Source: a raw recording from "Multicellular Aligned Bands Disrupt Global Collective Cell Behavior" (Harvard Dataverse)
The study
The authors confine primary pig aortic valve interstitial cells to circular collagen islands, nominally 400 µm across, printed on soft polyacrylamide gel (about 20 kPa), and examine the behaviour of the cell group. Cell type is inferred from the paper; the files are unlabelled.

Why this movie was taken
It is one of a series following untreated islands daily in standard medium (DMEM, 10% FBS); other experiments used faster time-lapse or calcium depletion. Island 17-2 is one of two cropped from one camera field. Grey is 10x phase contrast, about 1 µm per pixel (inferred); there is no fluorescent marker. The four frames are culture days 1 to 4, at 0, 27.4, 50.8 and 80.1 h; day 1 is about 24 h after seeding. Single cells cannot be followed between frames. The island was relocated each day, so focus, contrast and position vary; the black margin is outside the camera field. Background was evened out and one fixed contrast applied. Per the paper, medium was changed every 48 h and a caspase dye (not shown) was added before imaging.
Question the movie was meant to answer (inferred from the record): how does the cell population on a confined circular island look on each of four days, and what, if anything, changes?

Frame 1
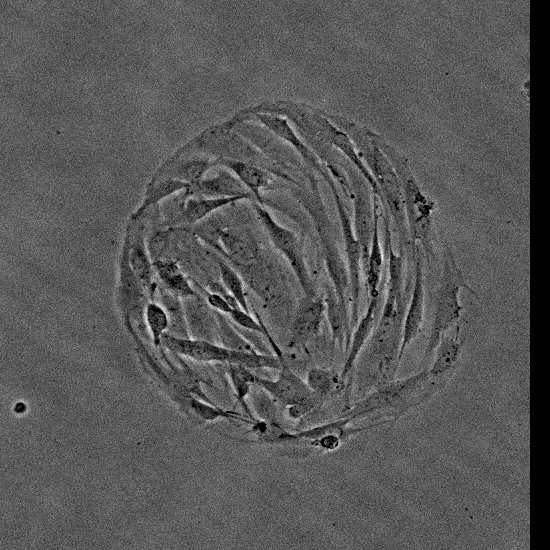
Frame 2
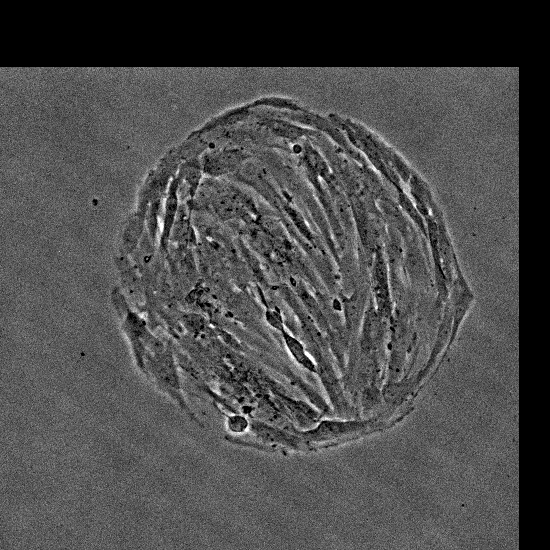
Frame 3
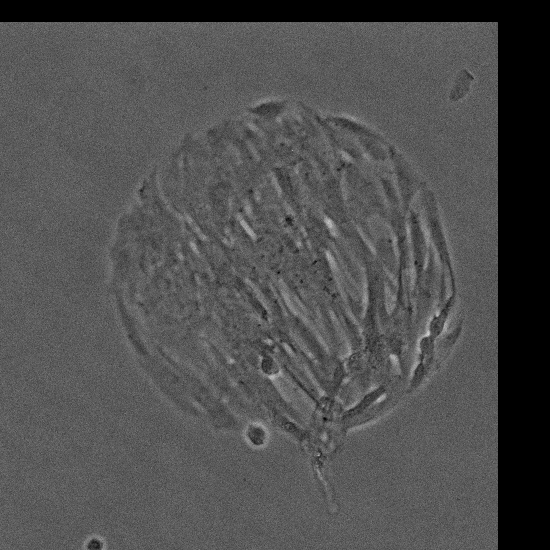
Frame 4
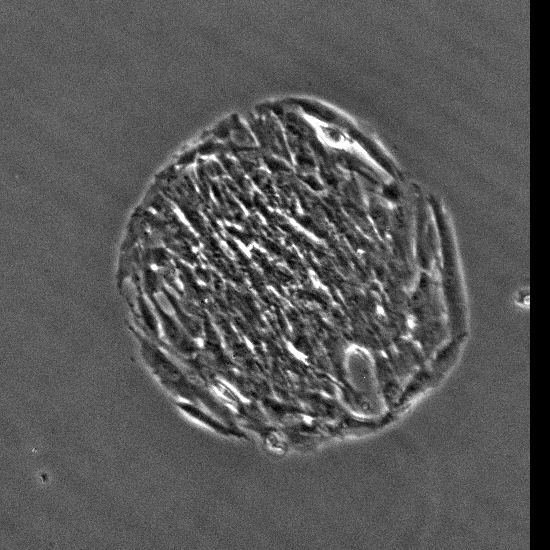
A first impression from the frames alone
Spindle convergence precedes the rim knot at the same site by one to two days. Frames show: spindles already funnel toward this stretch of rim at 0 h, and more clearly at 27 h. At 53 h a compact knot with a strand sits there. At 27 h the rim is still covered by edge-following cells, so the orientation pattern comes before visible aggregation. Established: in aligned cell layers, points where orientations converge can gather stress and cells. Inference: the early focus may predict where this tissue later piles up or weakens. A local flaw in the collagen could instead cause both the focus and the knot.

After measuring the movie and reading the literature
Cell alignment focus marks where clump later forms
In one round island of cells (inferred to be pig heart-valve cells), the place near the edge where elongated cells fan together on day 2 lay within about 10 degrees of a cell clump on day 3; across four islands 6 of 10 late clumps, gaps or notches lay within 15 degrees of such a place, too few and too unblinded to show prediction.

Missing tests come first. No traction, collagen or cell-tracking data exist here, so cause cannot be tested, and late events were scored by eye without blinding in four islands. The first reader's observation holds for one knot in one island; the idea that the focus predicts the knot remains open.

Elongated cells lining the wall of a disc must leave two comet-shaped (+1/2) orientation defects (established; reviewed in PMC8767198). All four islands show this by day 2 (order 0.88-0.94). In 17-2 the lower focus is at 66+/-2 deg on day 2, whatever smoothing is used and even when the later knot's sector is left out. On day 1 it is interior and loose: 86+/-7 deg, or 91-99 deg with that sector left out. At 27 h the rim below is still covered by edge-following cells. On day 3 a knot with an outward strand stands at 75 deg, 10 deg from the day-2 focus. On day 4 the knot is not seen; a smooth pocket lies at 56 deg, but it is not as flat as background (5.5 against 2.8), so I do not call it bare.

Chance alone puts one knot this close to one of two foci about one time in ten. Pooled, 6 of 10 late events in 3 of 4 islands lie within 15 deg of their own day-2 foci. Mean distance is 23 deg against 47 deg for random rotation (p = 0.009), and the true pairing of maps and islands ranks first of 24 (p = 0.042). Against this: day-1 maps fail (4 of 10; p = 0.07 and 0.125); 8-1 fails (0 of 3); a notch in 17-2 is 88 deg away; without 27-1 the swap test gives 0.083; and no other island makes a knot with a strand (0 of 3). Four island axes share a quadrant, so a common gel, stamp or flow direction may set both bands and weak sides. A collagen flaw is not excluded.

Images are single daily planes, so averaging or projection did not create the result. Rotation of this dish between visits could not be measured independently; landmarks in 8-2 hold within 3 deg.

My inference is that the ends of an aligned contractile band concentrate load, and cells clump or peel there. Its nearest opened precedent is myoblast accumulation at stationary +1/2 defects (PMC10019763). The source paper, about aligned bands, could not be opened; I recall, unverified, that it reports raised traction and detachment at band ends. What might be new is only the focus-then-knot order near a confining rim, seen once.

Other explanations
(1) Coincidence, or debris caught at the rim: about 20%. For: one knot, chance about 0.1, frame 3 has loose cells and fragments, knot and strand gone at 80 h. Against: spindles and rim cells bend into the knot.
(2) Shared external direction (stamp, gel drag, flow): about 15%. For: day-2 axes of four islands are 61, 48, 12, 37 deg (R 0.81, approximate p 0.07), and the 27-1 and 8-2 tears fit other islands' foci nearly as well (0-12 deg for several). Against: the knot fits other islands' foci poorly (31, 84, 48 deg), and the true map pairing ranks first of 24, barely.
(3) Local collagen or gel flaw: about 10-15%. For: same sector over days; no collagen label, so not excluded. Against: the focus moves between days 1 and 2, and paired foci are expected from the disc shape alone.
(4) Image handling: under 5% for the focus and knot themselves; a few degrees of the match could come from it (see tried_and_rejected).

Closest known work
Nearest opened: PMC10019763: C2C12 myoblasts accumulate at the head of stationary +1/2 defects before a second layer forms. Same: orientation focus first, pile-up later. Differs: no confining rim, other cell type, flow and density measured over many defects (15 stationary ones).
PMC8767198 (opened): reviews Duclos et al., two +1/2 defects at set positions for spindle cells in a small disc. Same pattern; no clump or tear followed.
PMC13469578 (opened): hole model, citing experiments in which MDCK holes on soft gel correlate with defects; not a confined rim.
PMC13594122 (opened): myoblast fusion gathers at compressive +1/2 defects; different outcome.
PMC10372565 (opened): says accumulation at positive defects is common but not universal; explains its fibroblast density by division rather than crawling.
PMC10334361 (source; not opened): same islands and bands; endpoint detachment recalled only.
Left as new: at most the day-2-focus to day-3-knot sequence near a confining rim in this cell type, n = 1.

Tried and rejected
Automatic edge profile: finds the strand and the 27-1 tears, but debris and neighbouring cells give false spikes in 8-1 and 8-2. Automatic empty-area finder: clear for 27-1 only; missed the 17-2 pocket and 8-2 day-4 gaps (the latter partly outlined), so those were placed by eye. Automatic tears alone: 2 of 2, rotation p = 0.018, but swap p = 0.25.
'Pocket as flat as background', stated in my first draft, is withdrawn: the first window gave SD 18 against 3-4, the flattest patch 5.5 against 2.8.
Rotation between visits: polar cross-correlation was uninformative (peaks 0.04-0.12; main frames 2 to 3 best at a 16 deg shift, cc 0.12), so rotation of 17-2 is not measured independently. A pair of gel landmarks in 8-2 keeps its bearing within about 3 deg over four frames (154.9, 154.2, 154.3, 157.2), which argues against large rotation in that dish only. The stable 61-64 deg axis of 17-2 is not independent, as it is the tissue itself.
Raw data effects: single daily images, not averaged or projected. Cropping shifts position, handled by circle fits; frame 3 has lower contrast and different focus, which could hide or alter small structures but does not create the strand. One focal plane cannot show whether knot cells lie above others. A day between frames hides how the knot formed. Frame-4 orientation in torn 27-1 was not used.

